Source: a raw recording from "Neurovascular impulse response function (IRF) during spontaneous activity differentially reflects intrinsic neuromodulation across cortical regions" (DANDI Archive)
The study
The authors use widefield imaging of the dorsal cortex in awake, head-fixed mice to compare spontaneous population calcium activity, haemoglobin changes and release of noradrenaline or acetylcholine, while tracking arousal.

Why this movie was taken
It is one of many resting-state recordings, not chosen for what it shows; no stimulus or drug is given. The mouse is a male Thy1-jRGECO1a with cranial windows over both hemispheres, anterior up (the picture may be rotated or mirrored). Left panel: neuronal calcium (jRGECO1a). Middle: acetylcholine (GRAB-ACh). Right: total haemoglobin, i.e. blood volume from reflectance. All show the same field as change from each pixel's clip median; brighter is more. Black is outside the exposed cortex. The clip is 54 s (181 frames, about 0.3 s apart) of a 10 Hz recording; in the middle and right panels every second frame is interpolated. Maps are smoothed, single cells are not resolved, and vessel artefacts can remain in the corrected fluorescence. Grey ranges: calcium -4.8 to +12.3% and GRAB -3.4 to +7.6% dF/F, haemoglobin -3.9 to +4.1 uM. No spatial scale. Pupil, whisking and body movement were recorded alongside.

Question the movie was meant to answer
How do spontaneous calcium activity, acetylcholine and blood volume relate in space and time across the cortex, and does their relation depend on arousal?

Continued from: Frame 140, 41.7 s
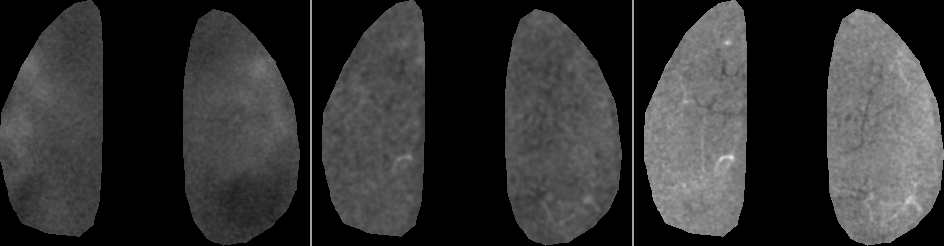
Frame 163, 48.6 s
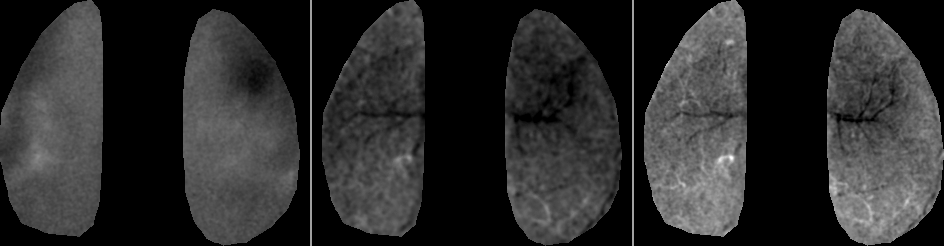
Pyramidal neurons leave the alternation of local foci and troughs for one broad bilateral activation, then return to lateral firing. Calcium is low over most cortex at 45.0 s. Anterolateral edges fire on both sides at 45.6–45.9 s, and by 46.2 s medial, lateral and posterolateral cortex is active on both sides, weaker (about 3%), wider and more posterior than earlier bursts. By 47.4 s mirrored lateral edges dominate; by 48.0–48.6 s one anterolateral territory is deeply quiet while a lateral focus persists opposite.

Diffuse GRAB-ACh starts climbing just after 45.0 s, with the anterolateral firing and before the broad activation, and reaches about 2% at 46.8 s. Tissue haemoglobin changes by only about 0.2 µM and vessel outlines are faint, making this stronger evidence than most earlier rises for widespread acetylcholine release. The pupil widens from 56 to 59% and whisking is raised, which fits arousal.

Posterior branches fill by 47.4 s, a plausible delayed response to posterior firing. By 48.6 s the transverse vessel and its anterior branches empty abruptly, most in the hemisphere with the trough, about half a second after calcium there fell. A vascular response to lost activity is possible at that delay, though pressure changes or constriction could contribute. GRAB-ACh darkens along the same tree, so its local fall is heavily contaminated. The calcium trough lacks that vessel shape, so it is probably neuronal.

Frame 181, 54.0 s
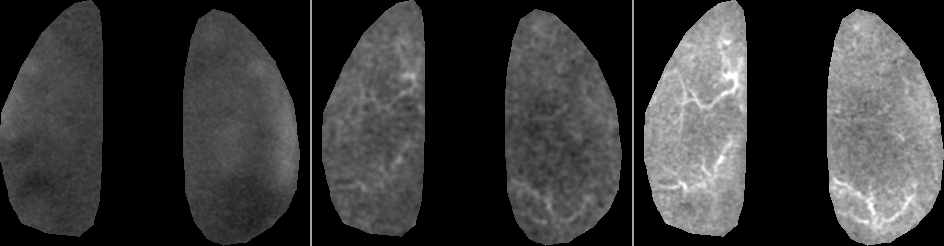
Blood volume now rises and stays mostly raised while pyramidal neurons are mostly quiet, the clearest separation of the two in this clip. By 49.5 s tissue haemoglobin is above its median over nearly all the cortex, by about 0.8 µM on average, and an anteromedial tree and the posterior vessels fill and stay full through 54.0 s. Calcium is mostly below its median, with only passing events: scattered foci, mirrored frontal firing at 51.3 s, near-complete quiet at 51.6 s, a weak broad rise at 53.7 s, then a lateral strip in one hemisphere at 54.0 s beside posterolateral troughs on both sides.

Such sustained filling outlasts any local event and so probably reflects vessel tone or venous pooling. Falling noradrenaline could relax arterioles, but the pupil holds at 57–59% and whisking is slightly raised, so declining arousal is not recorded; slow vasomotion is another guess. My link at 47.4 s between posterior filling and posterior firing is therefore weaker.

The emptied transverse vessels mostly recover by 51.3 s, but medial branches in one hemisphere transiently empty again at 51.6–52.8 s, and tissue haemoglobin dips with them.

Diffuse GRAB-ACh stays within about half a percent of its median while blood volume is high, so a sustained surge of acetylcholine is an unlikely driver. Its bright vessels copy haemoglobin and are probably contamination.

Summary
Pyramidal neurons across the dorsal cortex alternated between synchronous bilateral bursts in medial-central cortex and local lateral, anterolateral or frontal activity. The bursts, probably shared by callosal or subcortical drive, were under way at 0.0 s and recurred around 3.9, 9.3, 10.8–11.7, 14.1, 20.1, 23.1 and 24.6 s. Most collapsed within a second of their last peak, often leaving troughs (12.6, 21.0 s). From about 25 s local events dominated, with only weak broad activations, the widest at 46.2 s.

After several bursts, branching vessels, probably arterioles, and surrounding tissue filled (5.7, 12.0, 14.4 s). Over medial-central cortex haemoglobin followed calcium best at 0.6–0.9 s (r about 0.7), as neurovascular coupling predicts. A local response of nearly 4 µM followed anterolateral firing at 34.2 s. From 49.5 to 54.0 s, however, blood volume stayed mostly raised while calcium was mostly low.

Diffuse GRAB-ACh changed more broadly and slowly. Overall it followed mean calcium by 0.3–0.6 s (r about 0.76) and fell well below its median at 7.8, 16.2 and 22.2 s, consistent with varying basal forebrain release.

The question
Calcium and blood volume often share territory, with blood lagging by roughly 0.5–1 s or, in the largest burst, longer to its peak. The relation is not fixed: the peak medial-central correlation falls from about 0.7 before 25 s to 0.4 afterwards, when calcium also varies less, and the two separate at 49.5–54.0 s.

Acetylcholine is spatially broader than calcium and mostly rises with or after it: it climbs after burst onset near 2.4 and 10.8 s and does not visibly rise before 13.8 s. A lead over broad activity is clearest at 45–46.8 s, where haemoglobin barely changes. The low at 7.8 s is ambiguous, because haemoglobin is then also near its clip minimum. Calcium still predicts GRAB-ACh after total haemoglobin is accounted for, but oxygenation is not shown and vessel residue remains.

Arousal is partly answered. In 2 s averages, mean calcium follows whisking closely (r = 0.82; 0.78 in another clip of this mouse, 0.56–0.59 in clips from two others), GRAB-ACh less so (0.58), and haemoglobin hardly (0.07). Body movement does not explain calcium here (−0.12). The pupil is widest (59–65%) during most bursts and narrowest (51%) at 24–28 s, but bursts do not return when it partly recovers. One clip cannot show that arousal changes the coupling itself, and 2 s averages cannot order whisking and firing.

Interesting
First, posterior and anteromedial vessels oppose the tissue: under-filled early (2.4–5.4 s), full at the end (54.0 s). Much of this is a slow climb over the whole clip, with briefer emptying added during bursts. Active cortex may divert blood, or arousal may constrict these vessels. The observation is fairly secure, its cause is not. Two-photon diameter and flow measurements with noradrenaline imaging would identify vessel type and test this.

Second, bursts leave unequal deep troughs, often anterolateral or posterolateral (12.6, 21.0 s). Local inhibition or lost thalamic input could explain them. I am confident of the troughs but not the mechanism; interneuron and thalamic axon imaging, then silencing each, could separate these.

Third, large vessels empty abruptly as some bursts begin (10.8, 19.2, 24.6 s), while body movement is at baseline. At 10.8 and 19.2 s the trees lack paired edges, so real emptying is likelier than displacement. Haemoglobin was sampled every 0.6 s, so whether emptying leads firing is unknown. Venous pressure or sympathetic constriction with a whisking bout are guesses. Faster haemoglobin imaging aligned to whisking, then adrenergic blockade, would test this.

